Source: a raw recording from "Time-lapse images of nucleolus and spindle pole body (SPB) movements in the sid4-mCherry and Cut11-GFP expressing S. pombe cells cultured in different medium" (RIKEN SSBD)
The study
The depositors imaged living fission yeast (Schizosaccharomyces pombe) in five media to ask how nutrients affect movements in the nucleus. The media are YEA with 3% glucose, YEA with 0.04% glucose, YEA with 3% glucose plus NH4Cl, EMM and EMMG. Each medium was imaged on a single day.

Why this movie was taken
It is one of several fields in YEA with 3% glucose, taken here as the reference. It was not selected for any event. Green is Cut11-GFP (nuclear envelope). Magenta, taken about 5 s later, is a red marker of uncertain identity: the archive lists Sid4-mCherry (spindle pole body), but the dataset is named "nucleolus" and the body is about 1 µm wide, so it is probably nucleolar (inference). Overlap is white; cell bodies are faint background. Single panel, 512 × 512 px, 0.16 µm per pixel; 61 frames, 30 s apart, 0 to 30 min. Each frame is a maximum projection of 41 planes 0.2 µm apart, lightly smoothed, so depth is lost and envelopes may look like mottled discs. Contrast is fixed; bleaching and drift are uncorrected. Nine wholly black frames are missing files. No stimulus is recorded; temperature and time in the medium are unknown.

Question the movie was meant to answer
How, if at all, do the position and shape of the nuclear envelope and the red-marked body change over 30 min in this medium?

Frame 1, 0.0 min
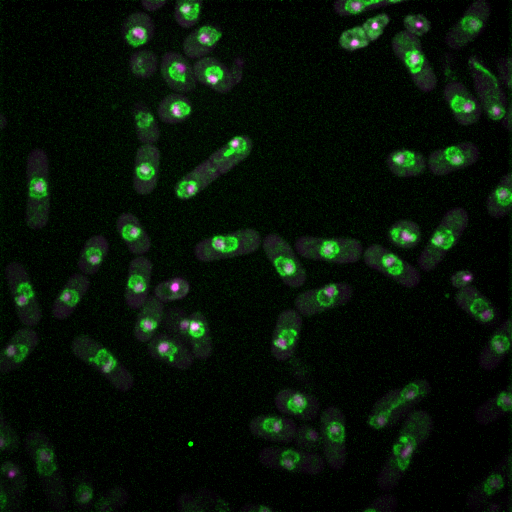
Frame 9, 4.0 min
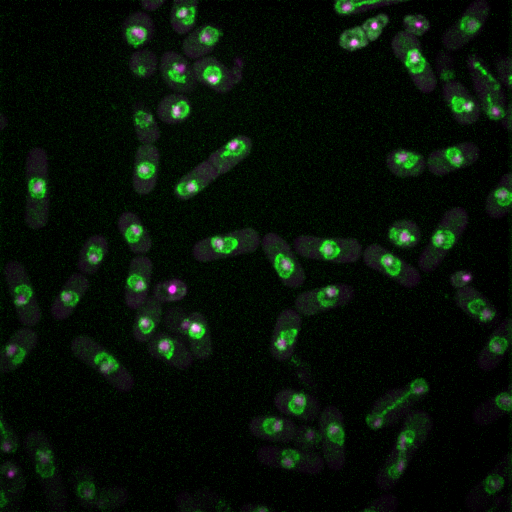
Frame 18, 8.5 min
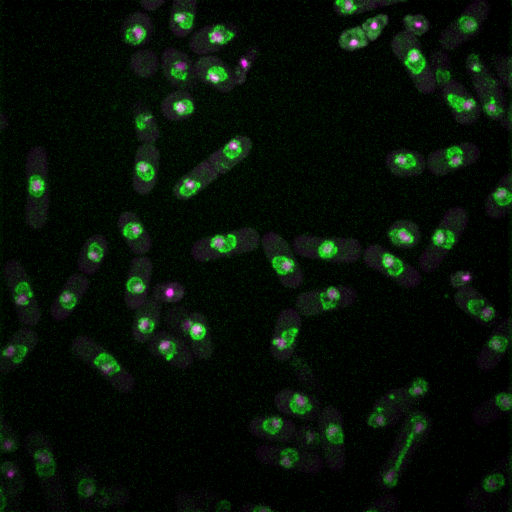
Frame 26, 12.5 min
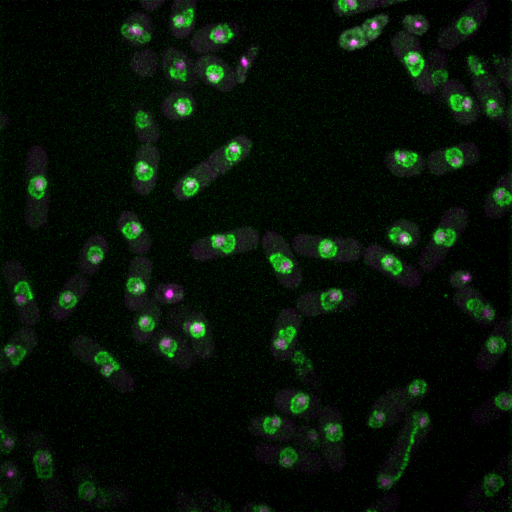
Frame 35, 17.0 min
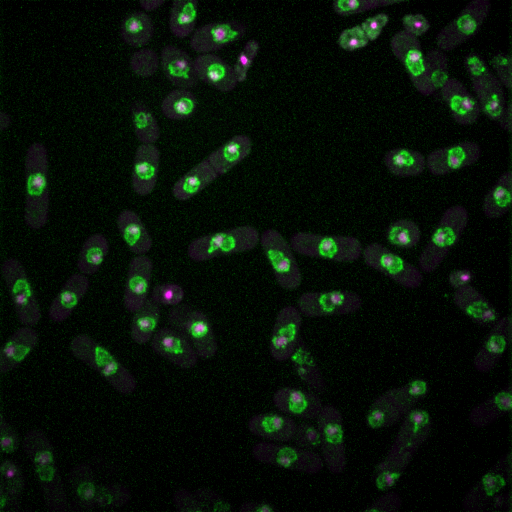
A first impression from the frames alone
Envelope points often arise opposite the marked body, and one nucleus keeps such a point nearly all movie. This nucleus carries a bright Cut11 nub away from its marked body in most frames, and the nub swings from the lower to the right-hand side. Brief points in other nuclei often lie opposite the marked body too: below centre at 7.5-11 min, the cell to its right at 13.5 and 24.5 min, and far lower left at 15-16 min. In interphase fission yeast the spindle pole body generally lies opposite the nucleolus and connects to cytoplasmic microtubules. I infer that many points may be the pole body site being pulled or pushed, so envelope fluctuation may have a preferred axis set by the nucleolus. There are exceptions: the central nucleus's 17 min point and the below-centre bud at 18.5 min lie near the marked body.

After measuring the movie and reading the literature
Nuclear points follow cell length, not the nucleolus
One yeast nucleus does keep a bright point opposite its marked body for half an hour, but across about 180 nuclei in six movies such points are no more common opposite the marked body than beside it, and in 116 of 129 measurable nuclei they tend to lie along the length of the cell.

The tests that would settle the cause could not be run: there is no confirmed pole-body marker, no tubulin, no drug treatment, and only projected images. What follows is about where envelope points lie.

One nucleus, left of centre, does what the first reader described. A bright Cut11 bump stays on its envelope for nearly the whole 30 minutes. In all 46 tracked frames it lies more than 120° from the red-marked body, and it shifts from the lower side to the lower right by about 30° while the body hardly moves. It is rare: only 2 of 184 nuclei have a bright far-side point in at least half their frames, and the second looks like the bright far rim of a two-lobed nucleus.

The wider claim does not hold. Of the three named examples, one is opposite at the stated times, one opposite but oblique, and one is on the marked body's side. Leaving out the nub nucleus, I measured transient outward excursions in 182 nuclei of six movies and three media. By count, 34% lay opposite the marked body and 37% on its side. By nucleus, 90 leaned opposite and 78 to the same side. The method put 31 of 37 excursions of the nub nucleus on the far side, so it can see the effect. Two measures do lean the reader's way: larger points (76 vs 53 nuclei, p = 0.052), and bright points, which are biased because pores are reported to be sparse over the nucleolus. A third, static protrusions, leans the other way. A modest bias for large points therefore remains possible.

What the points follow is the cell. In 116 of 129 nuclei in elongated cells, excursions lie along the cell's long axis, and in 87 of 91 for larger points. Shuffling the axes between nuclei abolishes this. Where the nucleus itself is elongated across the cell, 29 of 31 still follow the cell. Projection cannot easily produce this, though cell outlines are faint and short or upright cells were not scored.

This pattern is expected. Papers I opened describe microtubule-dependent envelope deformation and pole body oscillation along the cell axis, and stronger fluctuation near the pole body. Microtubules were not seen here, so they are inferred. The lasting nub might be the pole body, but red signal there is no higher than control and pores are reported to be reduced near the pole body; a pore cluster or membrane remnant is as likely.

The record has no paper text and searches found no source paper. The result is one real rare case, a general rule not supported, and an ordinary pattern.

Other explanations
1. Points mark the spindle pole body opposite the nucleolus (about 15% as the main rule; about 35% for the single nub). For: textbook layout; larger fluctuations reported near the pole body; nub opposite in 46/46 frames; large points lean opposite, p = 0.052. Against: no bias over 182 nuclei; red at the nub 20.7 vs 21.2 at control points, so no Sid4-like spot, though the red marker may not include Sid4; pores are reported reduced near the pole body.
2. The nub is a pore cluster, membrane stack or mitotic-bridge remnant (about 40% for that nucleus). For: 1.76 times rim brightness. Against: its origin before frame 1 is unseen; Cut11 alone cannot separate these.
3. Two-lobed nuclei with the nucleolus in the smaller lobe make the far end look pointed (contributes, about 40%). For: below-centre and lower-left nuclei are two-lobed. Against: the main nub is a discrete bump.
4. Artefact (about 2% for the nub; about 10% for the axis bias). The nub persists across consecutive frames. Projection cannot create alignment with each cell's own axis, and shuffled axes abolish it, but projection can hide depth-directed points, and touching cells could distort axes. Bleaching is slight; black frames were excluded.

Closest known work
Nearest: PMC8015250 (opened, passages), which cites Tran et al. 2001 for microtubule-dependent pole body oscillation parallel to the cell's long axis and similar envelope deformation. Same: the long-axis pattern. Differs: here only the count of points per nucleus against the cell and nucleolar axes is added; Tran et al. was not opened. PMC6829894 (opened, passages): review saying fluctuations respond to microtubule forces and are more prominent near the pole body, with the nucleolus distant from it. Same: the reader's mechanism. Differs: no angle to the nucleolus in the passages read. PMC8967992 (opened, passages): pore density reduced over the nucleolus and around the pole body, against a bright Cut11 nub being the pole body. PMC13201548 (not opened, abstract only): envelope protrusions in starvation-induced nucleophagy; different condition. Left as new: little beyond the negative result about the nucleolus side.

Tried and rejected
Static protrusions by morphological opening at two thresholds and two heights leaned towards the marked body, partly because the nucleolar lobe counts as a protrusion; replaced by excursions above each nucleus's own median outline after adding the red body to the mask. Bright-nub counts lean opposite in the main movie (131 of 197 frames beyond 120°), but two nuclei give 59 of those 197; averaged per nucleus, 53 vs 34% (main), 47 vs 37% (field11) and 52 vs 22% (field12) lie beyond 120° vs within 60°. This favours the reader but is confounded, since selecting bright rim avoids the pore-poor nucleolar rim. Red at the nub tip: none above control. The long-axis result was rechecked with longer cells only (87 of 98) and shuffled axes.

